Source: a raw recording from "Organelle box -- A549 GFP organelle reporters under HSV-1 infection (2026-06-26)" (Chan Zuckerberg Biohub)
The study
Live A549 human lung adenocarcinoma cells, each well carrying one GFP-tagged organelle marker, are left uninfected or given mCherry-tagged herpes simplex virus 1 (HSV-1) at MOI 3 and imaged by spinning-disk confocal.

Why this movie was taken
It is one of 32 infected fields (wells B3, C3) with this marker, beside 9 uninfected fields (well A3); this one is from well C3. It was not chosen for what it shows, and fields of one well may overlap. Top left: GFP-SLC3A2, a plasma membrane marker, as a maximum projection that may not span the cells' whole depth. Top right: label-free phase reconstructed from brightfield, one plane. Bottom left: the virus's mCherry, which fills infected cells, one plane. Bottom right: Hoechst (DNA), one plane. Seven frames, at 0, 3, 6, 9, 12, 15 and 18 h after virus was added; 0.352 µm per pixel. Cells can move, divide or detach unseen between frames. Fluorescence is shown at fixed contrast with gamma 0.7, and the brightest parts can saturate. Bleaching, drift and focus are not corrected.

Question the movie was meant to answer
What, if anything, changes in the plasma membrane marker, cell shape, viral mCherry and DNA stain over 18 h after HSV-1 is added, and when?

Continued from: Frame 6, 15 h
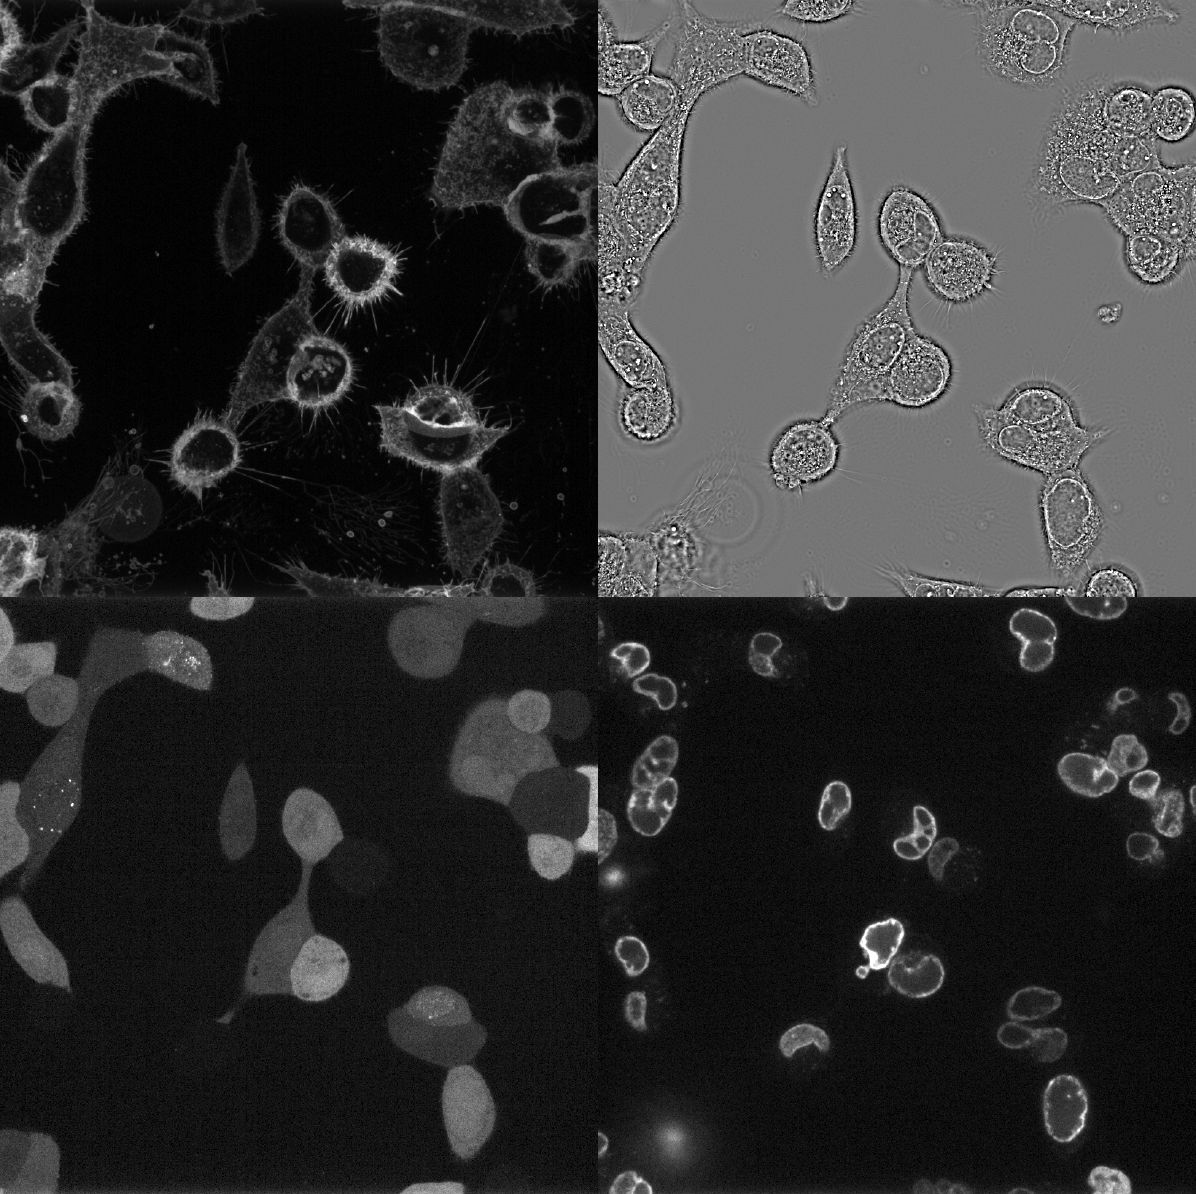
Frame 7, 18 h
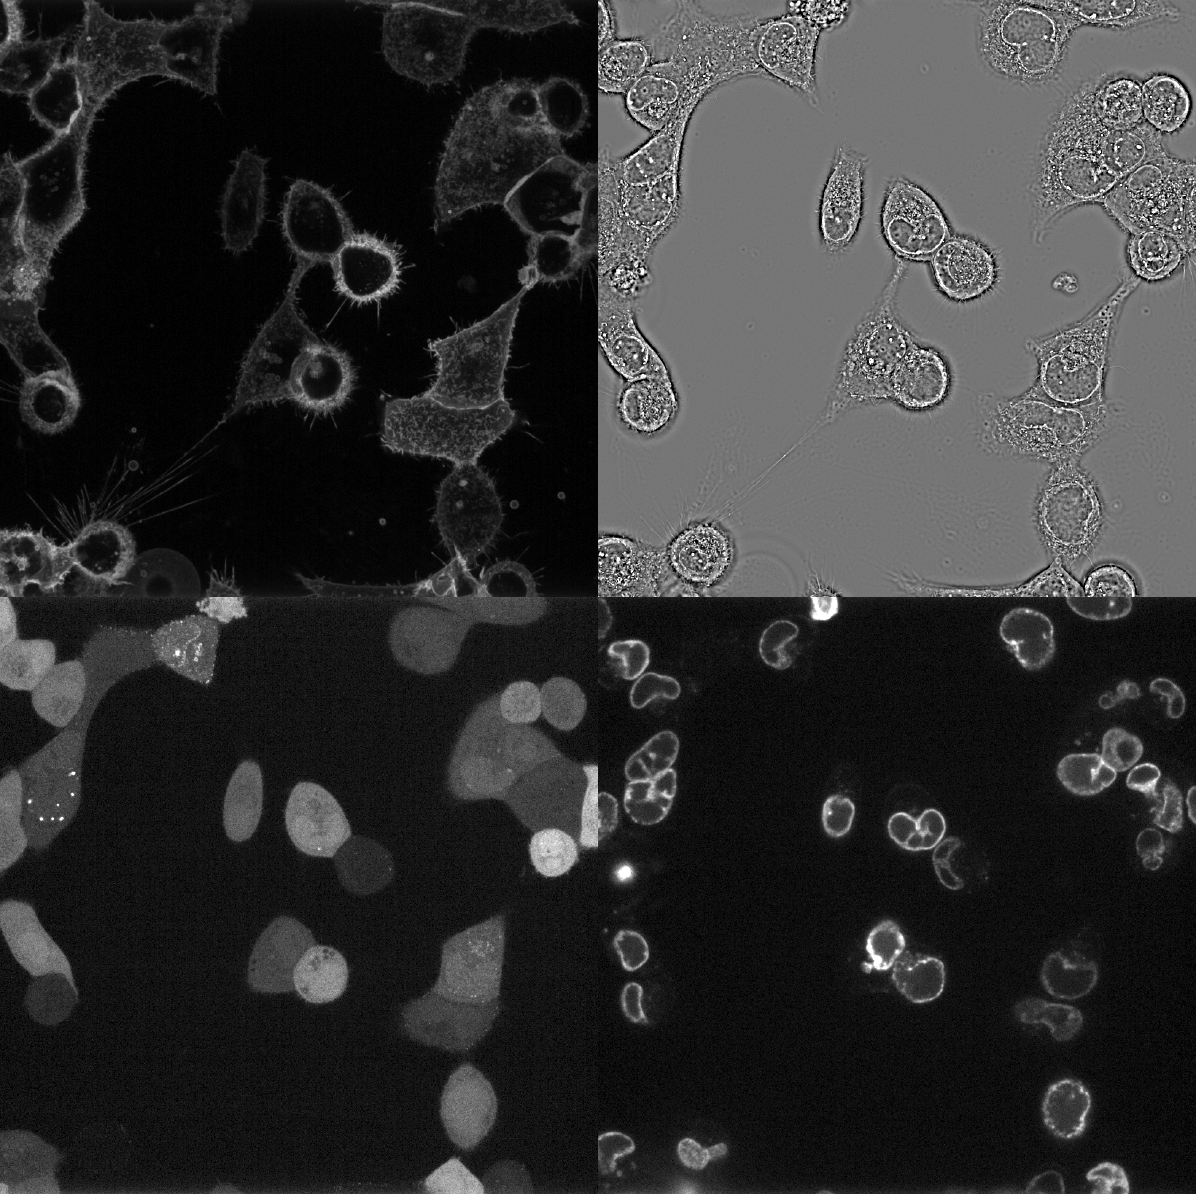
Late infection now brings an apparent death at the upper edge, while most cells remain intact. An mCherry-bright cell there, smooth with rim-like DNA at 15 h, has compact, very bright Hoechst, a ragged blebbing body and only dim SLC3A2. Viral damage probably killed it, though it is partly out of view.

Late starters still drive the mCherry rise: the spindle cell and two round upper-right and right-edge cells brightened, while the first expresser stayed level and its partner stopped rising. mCherry puncta in the upper-left cells have enlarged, perhaps protein collecting in lysosomes.

The upper central nucleus now has two large Hoechst-rimmed hollows, consistent with growing replication compartments. The first expresser's bud now lies close against its nucleus, another position of a long-standing feature.

The lower-right mCherry-positive pair has re-spread, its thick SLC3A2 fold replaced by a thin junction, and the late partner's patches have mostly gone, so membrane remodelling is partly reversible. The weakly mCherry-positive crescent-nucleus cell has probably left the cluster, trailing retraction fibres.

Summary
HSV-1 takes over the A549 nucleus while the cell surface, marked by SLC3A2, is repeatedly reshaped. At 0 h most cells were spread and in contact. By 3–6 h many had retracted or rounded, leaving SLC3A2-lined fibres over their former footprints; SLC3A2-covered area fell from 59% of the field at 0 h to 31% at 6 h and about 24% at 9 h, then held. Viral expression became detectable at 6 h, in a few cells. More cells switched on through 9–12 h, and late starters continued brightening to 18 h, although the first strong expresser stayed level from 9 h.

DNA became rim-enriched in one nucleus at 3 h, clearly hollow there by 6 h, and then in many nuclei as rings, crescents or divided compartments, about half of measured nuclei by 18 h. In other work, viral replication compartments push chromatin aside this way (PMC6832731); no viral DNA or protein marker confirms it here.

Surface contraction was partly reversible: some cells re-spread and rejoined neighbours between 9 and 18 h. Most stayed intact. One mCherry-bright cell apparently died by 18 h. Two others without clear viral signal probably died or detached early: a small cell condensed at 6 h, and the lower-left cell that rounded by 3 h.

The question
The movie, read beside controls, answers most of it. Viral mCherry is absent at 0–3 h, appears at 6 h and reaches most cells by 12–18 h. Hollow nuclei overlap with it, from one suggestive rim at 3 h to many at 12–18 h. Three uninfected fields show no mCherry and almost no such nuclei. Cell shape changes earliest (3–6 h), unevenly and not in step with mCherry. Uninfected cells instead kept spreading and dividing, covering 84–98% of the field by 18 h, while two other infected fields contracted on the same schedule. Contraction therefore goes with virus addition, although the controls share one well and whether they received a mock inoculum is not stated. SLC3A2 mostly redistributes with folds, fibres and junctions and stays on the surface. Its total projected signal falls about 3.5-fold, mainly with covered area, and remaining membrane also dims. It did not fall in uninfected fields, so bleaching alone is unlikely; changed height within the projection or real loss remain possible.

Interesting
1. Two adjacent upper-right cells at 0 h lack a visible junction by 3 h, and their two nuclei later share one mCherry fill, one hollowing well before the other. This could be virus-induced fusion, but overlap or an unclear boundary at 0 h is possible, and the uninfected line also contains binucleate cells. Confidence is low. Mixing cells with two cytoplasmic dyes and imaging every few minutes in 3D would test it.

2. The first strong expresser plateaus from 9 h, well below its later-starting, rounder partner, which rises until 15 h. Infection may limit its own output, or the flatter cell may put less signal in the imaged plane; another early, elongated cell plateaus at about twice its level, so flatness alone may not explain it. The difference is clear, its cause uncertain. Volume-integrated mCherry with a viral-protein stain would separate these.

3. Contraction precedes detectable mCherry and partly reverses in some cells, even as expression rises. Uninfected cells do not contract, so ordinary culture and imaging are poor explanations; the inoculum itself or early infection are better ones. The timing is fairly certain, the cause is not. Mock-treated, UV-inactivated and replication-blocked virus, imaged faster with adhesion markers, would distinguish them.

